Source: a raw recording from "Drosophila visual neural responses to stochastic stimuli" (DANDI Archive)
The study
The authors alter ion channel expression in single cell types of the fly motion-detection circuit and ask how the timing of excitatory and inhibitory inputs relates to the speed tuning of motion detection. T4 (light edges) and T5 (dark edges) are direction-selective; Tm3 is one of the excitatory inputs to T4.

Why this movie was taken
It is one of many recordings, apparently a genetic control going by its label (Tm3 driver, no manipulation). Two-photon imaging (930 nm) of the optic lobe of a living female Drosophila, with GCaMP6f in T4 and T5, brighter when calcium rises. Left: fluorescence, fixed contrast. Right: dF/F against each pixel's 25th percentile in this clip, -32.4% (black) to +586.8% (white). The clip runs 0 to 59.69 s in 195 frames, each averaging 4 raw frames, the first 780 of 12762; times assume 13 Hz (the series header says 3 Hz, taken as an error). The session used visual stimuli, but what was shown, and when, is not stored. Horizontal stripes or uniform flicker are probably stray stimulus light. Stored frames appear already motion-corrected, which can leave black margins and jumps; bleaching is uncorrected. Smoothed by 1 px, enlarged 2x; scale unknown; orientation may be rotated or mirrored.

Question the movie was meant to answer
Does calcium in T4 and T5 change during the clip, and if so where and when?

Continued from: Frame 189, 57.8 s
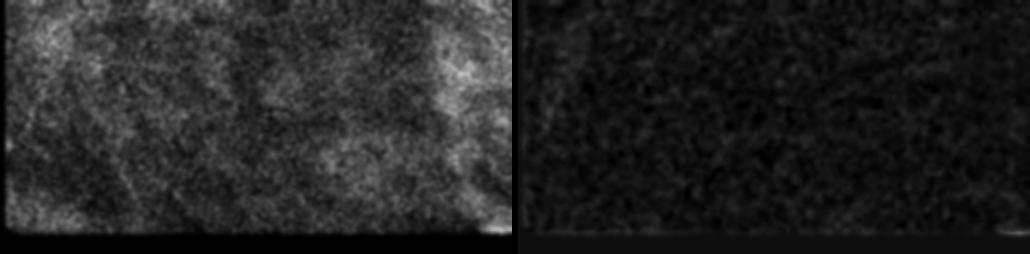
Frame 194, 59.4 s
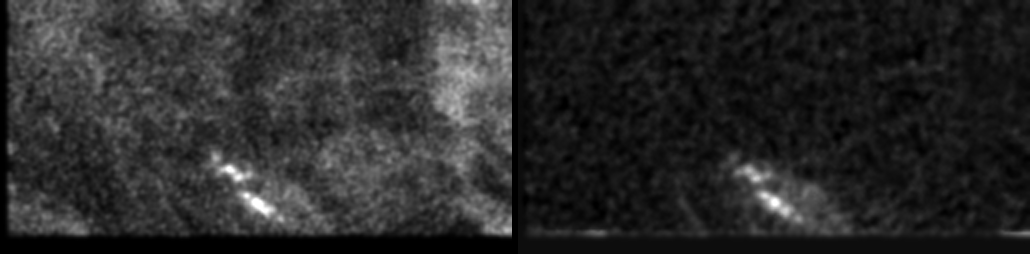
A fifth response begins in the T4 or T5 cells, in a different place from the faint strands I flagged at 57.8 s. Those strands sharpen at 58.2 s into parallel fibres with weak dF/F and decline after 58.5 s, probably a small calcium rise in processes of other columns. Calcium first appears strongly at 59.1 s, in beads along the lower margin. By 59.4 s two beaded clusters deeper in the field reach several-fold dF/F along one oblique band, with a weaker haze beside them, while the margin beads have dimmed. An edge exciting neighbouring eye columns in turn could do this, though so abrupt a handover may include a slight plane shift, since the thin resting fibre blurs too.

The arrangement closely repeats the first response, which began at 11.1 s at the same margin, also while the background was climbing and also after weak strands in the same neuropil. The onsets are 48 s apart, which is four times the 12 s between a light and a dark edge, so the same cells are probably answering the same light edge as the stimulus cycle starts again.

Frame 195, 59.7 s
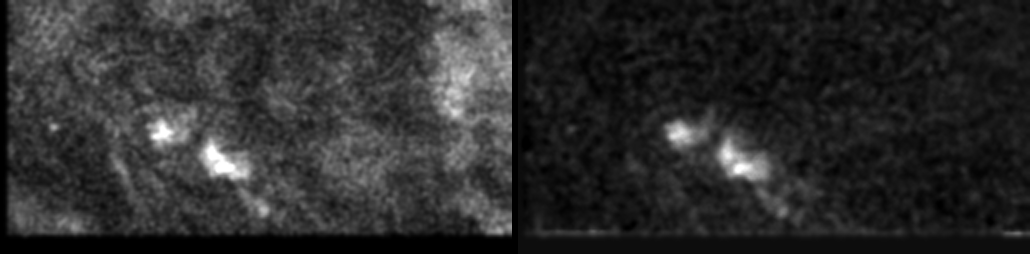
Calcium entry advances one step along the band of T4 or T5 processes, away from the lower margin, and the clip ends with this fifth response still under way. Within 0.3 s the cluster nearest the margin falls to a weak trail, the next one broadens and stays several-fold above baseline, and a new cluster lights up beyond it. The spacing of the two bright clusters changes and the dense resting neuropil stays in place, so the tissue has not simply slid sideways. Neighbouring cells are probably being excited in turn, as by an edge crossing their eye columns. The thin resting fibre becomes slightly brighter, which could be the start of calcium entry or a focus change; at this stage of the first response it was already filling.

The same sequence, in nearly the same places, appeared from 11.4 to 11.7 s, which strengthens the case for the same cells answering a repeated stimulus. Across the clip, calcium rises in five brief, local sweeps about 10 to 14 s apart, with quiet between them. Three accompany a rising background and two a falling one, consistent with alternating light and dark edges, but cell type, layer and stimulus are not identified directly.

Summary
T4 and T5 neurons combine fast excitation, such as Tm3 supplies to T4, with delayed or inhibitory inputs. From other work, motion in the preferred direction depolarises them, opens calcium channels and brightens GCaMP6f. Here the cells mostly rested near baseline, with five brief calcium sweeps along beaded processes, probably axon terminals. The first (11.1 to 13.8 s, traces gone by 15.1 s) ran from the lower margin to the upper edge and filled a fibre bundle, probably axons, one after another. The second (23.1 to 25.5 s) was weaker and took the same path. The third (33.2 to 35.4 s) and the weaker fourth (45.2 to 47.4 s) ran the opposite way along a neighbouring band. The fifth (from 59.1 s) repeated the first. An evenly added background rose with sweeps one, three and five and fell with two and four, probably stray screen light. Light edges followed 12 s later by dark edges, in alternating directions, would explain this. Focus shifts and tissue movement exaggerated some steps, especially from 12.6 to 13.5 s, but were far too small to make the sweeps.

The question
Yes, calcium changes during the clip, in five episodes. Rises in T4 or T5 processes are clear at 11.1 to 13.5, 23.4 to 25.2, 33.2 to 35.1, 45.5 to 47.4 and 59.1 to 59.7 s, strongest in the first, third and fifth. They occur in beaded clusters and fibres in one half of the field. A patch at the lower margin also brightened, most at 12.9 and 33.8 s. The dense neuropil at the far edge shows at most a doubtful rise of about a quarter near 33.8 s. Frames at 0.0 and 29.2 s show rest; 12.0, 24.3, 34.2, 47.1 and 59.7 s show activity. The raised fluorescence from about 14 to 20 and 36 to 44 s is not calcium, because dim and bright tissue gain equally; other control flies show a similar background at nearly the same times. Cell type, layer, true direction and stimulus cannot be read from this clip alone.

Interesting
1. Sweeps one and two share a band, and three and four share one beside it that runs the other way. From other work, each lobula plate layer holds terminals of T4 and T5 cells with one preferred direction [PMC5582866]. Two adjacent layers tuned to opposite directions would give this pattern, and another control recording (rec_15983300) shows similar neighbouring bands with opposite sweeps. I am sure of the order and places, fairly sure of the layers. Layer markers and known motion directions would test it.

2. The probable light edges drew much larger responses than the dark ones. T4 may be driven more strongly than T5 in this plane, or its terminals may lie more in focus, or the edges may differ in contrast or speed. I am sure of the difference, unsure of the cause. Separate T4 and T5 drivers, with the stimulus log, would test it.

3. The fifth sweep matches the first 48 s later in place and order. The same cells seem to respond reproducibly. I am fairly sure of the repeat, but one incomplete repeat cannot measure adaptation; aligning the rest of the recording to the stimulus would.

